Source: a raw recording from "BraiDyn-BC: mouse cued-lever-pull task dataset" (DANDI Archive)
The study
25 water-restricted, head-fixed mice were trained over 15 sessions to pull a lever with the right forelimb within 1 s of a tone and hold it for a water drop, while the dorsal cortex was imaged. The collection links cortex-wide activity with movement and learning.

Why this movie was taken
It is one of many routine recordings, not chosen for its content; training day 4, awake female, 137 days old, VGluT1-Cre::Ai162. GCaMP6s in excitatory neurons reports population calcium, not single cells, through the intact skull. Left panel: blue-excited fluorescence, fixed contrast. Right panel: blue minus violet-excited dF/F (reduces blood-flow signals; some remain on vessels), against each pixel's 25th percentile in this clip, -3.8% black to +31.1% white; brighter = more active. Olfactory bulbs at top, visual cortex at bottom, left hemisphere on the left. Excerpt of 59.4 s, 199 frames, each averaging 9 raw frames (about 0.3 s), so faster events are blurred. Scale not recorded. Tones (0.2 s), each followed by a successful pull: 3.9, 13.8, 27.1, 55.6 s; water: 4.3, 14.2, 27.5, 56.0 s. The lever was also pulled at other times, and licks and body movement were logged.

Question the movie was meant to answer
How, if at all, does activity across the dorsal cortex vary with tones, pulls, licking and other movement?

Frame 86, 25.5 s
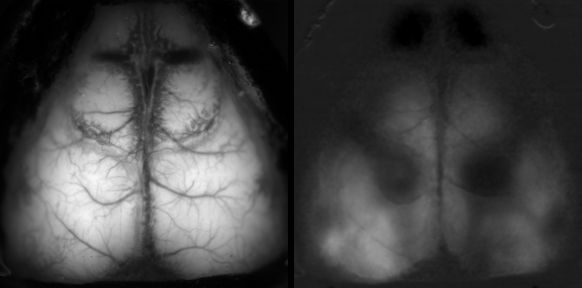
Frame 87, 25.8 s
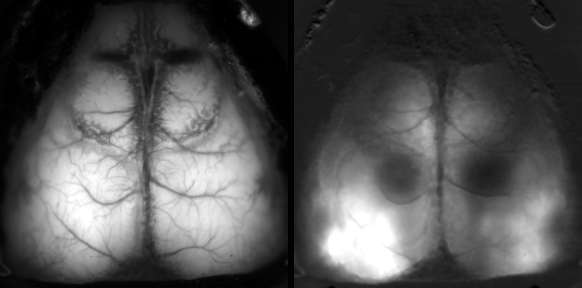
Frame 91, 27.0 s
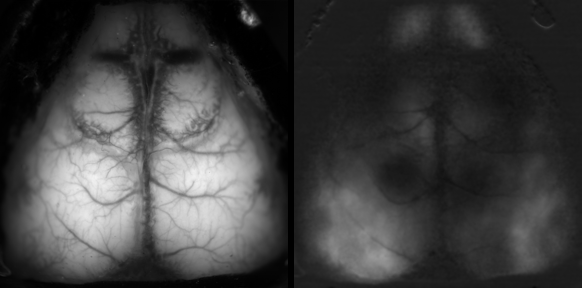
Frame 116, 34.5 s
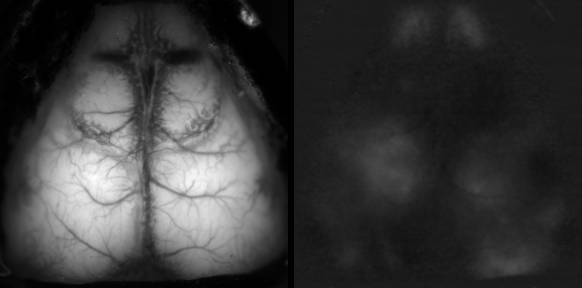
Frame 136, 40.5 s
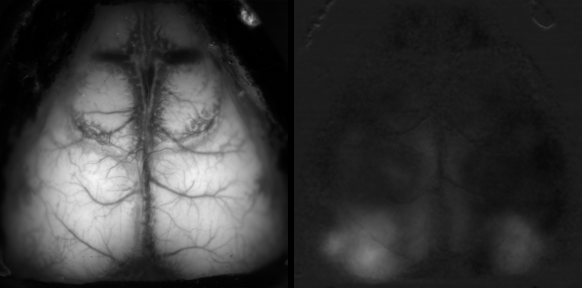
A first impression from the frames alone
Rare, steep uncued cortical surges that leave out the limb areas, with a changing lead hemisphere. Frames: at 25.8, 40.8 and 47.1 s excitatory calcium rises within one 0.3 s frame over midline and posterolateral cortex and decays in about 1 to 1.3 s. The limb patches lag or stay darkest. The strongest site moves from left posterior to both visual areas to right posterolateral cortex. No cue precedes the surges, and raw fluorescence rises too (notes). Known: resting mice show default-mode-like midline/posterior coactivation, and GCaMP lines can show interictal-like events. Inference: a network-wide burst in a still or disengaged state, with limb cortex held out by inhibition or missing thalamic drive. The variable site and area-specific sparing fit poorly with a single fixed epileptic focus but do not exclude one. The strength, one-frame onset and sparing are not explained by the task.

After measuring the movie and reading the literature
Brief uncued cortical surges, weakest in limb areas
Three times, with no tone, the midline and rear-side cortex of a fairly still mouse lit up for about a second while its limb areas rose less; about half of this mouse's steep surges look like this but only 1 of 29 in three other mice, and the cause is untested.

Cause cannot be settled here: pupil, face video, electrical recording, full frame rate and the violet channel alone were unavailable.

What is seen: in three of three named events (25.8, 40.8, 47.1 s) the cortex of a fairly still mouse brightened with no tone in the preceding 12 s or more. Midline cortex rose about 12-20% in its medial frontal part and visual or posterolateral cortex up to about 30%, with a width near one second. Raw blue fluorescence rose as much and shifts were at most 0.04 pixels, so neither projection nor subtraction made the events. Averaging nine frames does smear onset and width, the display saturates at 25.8 s, and a 59 s excerpt cannot give a rate.

Limb cortex rose at 0.31-0.52 of the rest. This survives moving the limb disks, and of 924 mirror-placed disk pairs only those at the limb patch (37) were low in all three events. But limb cortex is low, not silent: at 40.8 s it stepped up with the rest. In single events V1 (47.1 s) or anterior motor cortex (25.8 s) was as low, and the third map differs from the first two. Two surges built up in visual cortex a frame or more earlier, and the third came 0.4 s before a lever pull. 'Lead' hemisphere means only the stronger one.

Steep surges occur in all five other movies. The limb-poor form makes up 8 of 16 steep events in this mouse (5 of 11 outside this clip) and 1 of 29 in three other mice. It is a variant concentrated in one animal, not a rule, and two repeats depend on where the limb disk is placed.

The best reading, about 65%, is ordinary spontaneous coactivation in quiet wakefulness. The three surges fall in low-movement bins, and bulb activity rises about 0.9 s later; the source paper ties bulb, retrosplenial, auditory and visual traces to pupil dilation in one session, which makes small arousal changes plausible but untested. Against a simple stillness account, steep rises are not linked to low movement in the other movies, and 11 of 12 still, lever-free surges in other mice were not limb-poor. The bulb trails cortex generally, so its rise is not specific.

Hidden facial or pre-movement activity is the main rival. Interictal-like events are less likely: PMC5604087, the nearest paper opened, describes anterolateral, symmetric flashes, and the data authors report none; concentration in one mouse keeps this open. Inhibition or lost thalamic drive is untested. What is left as new is small: a frequent limb-poor form in one mouse.

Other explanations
1. Unlogged whisking, sniffing, eye movement or visual input, or pre-movement activity (47.1 s). About 20%. For: visual/posterolateral maximum, later bulb rise, pull 0.4 s after the third. Against: broad midline recruitment, low load signal. Not testable here.
2. Interictal-like events. About 12%. For: large, brief, steep, and the limb-poor form is concentrated in one mouse (8 of 16 versus 1 of 29). Against: about 0.9-1.2 s wide, variable and partly asymmetric maps, posterior maximum, unlike the anterolateral, nearly always symmetric events of PMC5604087; authors report no aberrant short, large activity (Fig. S2). Not excluded: 9-frame averaging hides width, and sharper symmetric frontal events occur on day 6 (1.5 s) and in GC#127 (47.7 s).
3. Active inhibition or missing thalamic drive to limb cortex. Not testable with this signal; may coexist with the best explanation. Scattered light could supply part of the small limb rise, so true limb activity may be lower still.
4. Haemodynamic, motion or display artefact. About 3%. Against: equal raw blue rise, shift at most 0.04 px, vessels darker than tissue at peaks.

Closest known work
Nearest opened: PMC5604087 (passages): epileptiform events by widefield imaging in 63 of 175 GCaMP6 mice. Same: large, brief, broad. Differs: anterolateral, nearly always symmetric, stereotyped; Ai162 not seen in the passages read.
PMC9722264 (passages): Emx1 x Ai162 mice without epileptiform activity; notes slow-wave-like activity also in awake rest. Differs: mainly contrasts anaesthetic states, anterior-posterior waves.
PMC5648115 (passages): awake spontaneous GCaMP6 activity has cingulate, motor, somatosensory, retrosplenial and visual networks. Differs: correlation maps, no single events.
PMC9876570 (passages): cortex-wide glutamate rise after awake ripples, largest in barrel, auditory and medial visual cortex. Differs: ripple-locked, other sensors.
Not opened (abstract openings): PMC5401891, PMC6829116, PMC3220684.
Left as new: the frequent limb-poor form in one VGluT1-Cre::Ai162 mouse; small and unexplained.

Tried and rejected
Motion, splice, background artefact: rejected. Violet-subtraction artefact: raw blue rises equally. Tone response: none within 12 s. Limb sparing as an artefact of region placement: ratio stays below 0.76 under shifts in the three events; only limb-patch disks are low in all three. But in two repeats it depends on placement (day 3 30.6 s up to 0.77, day 6 9.9 s up to 1.00). One stereotyped map: rejected. Limb sparing as a rule across mice: rejected, 1 of 29. Stillness as a general cause: not supported. Bulb rise as specific mark: rejected.

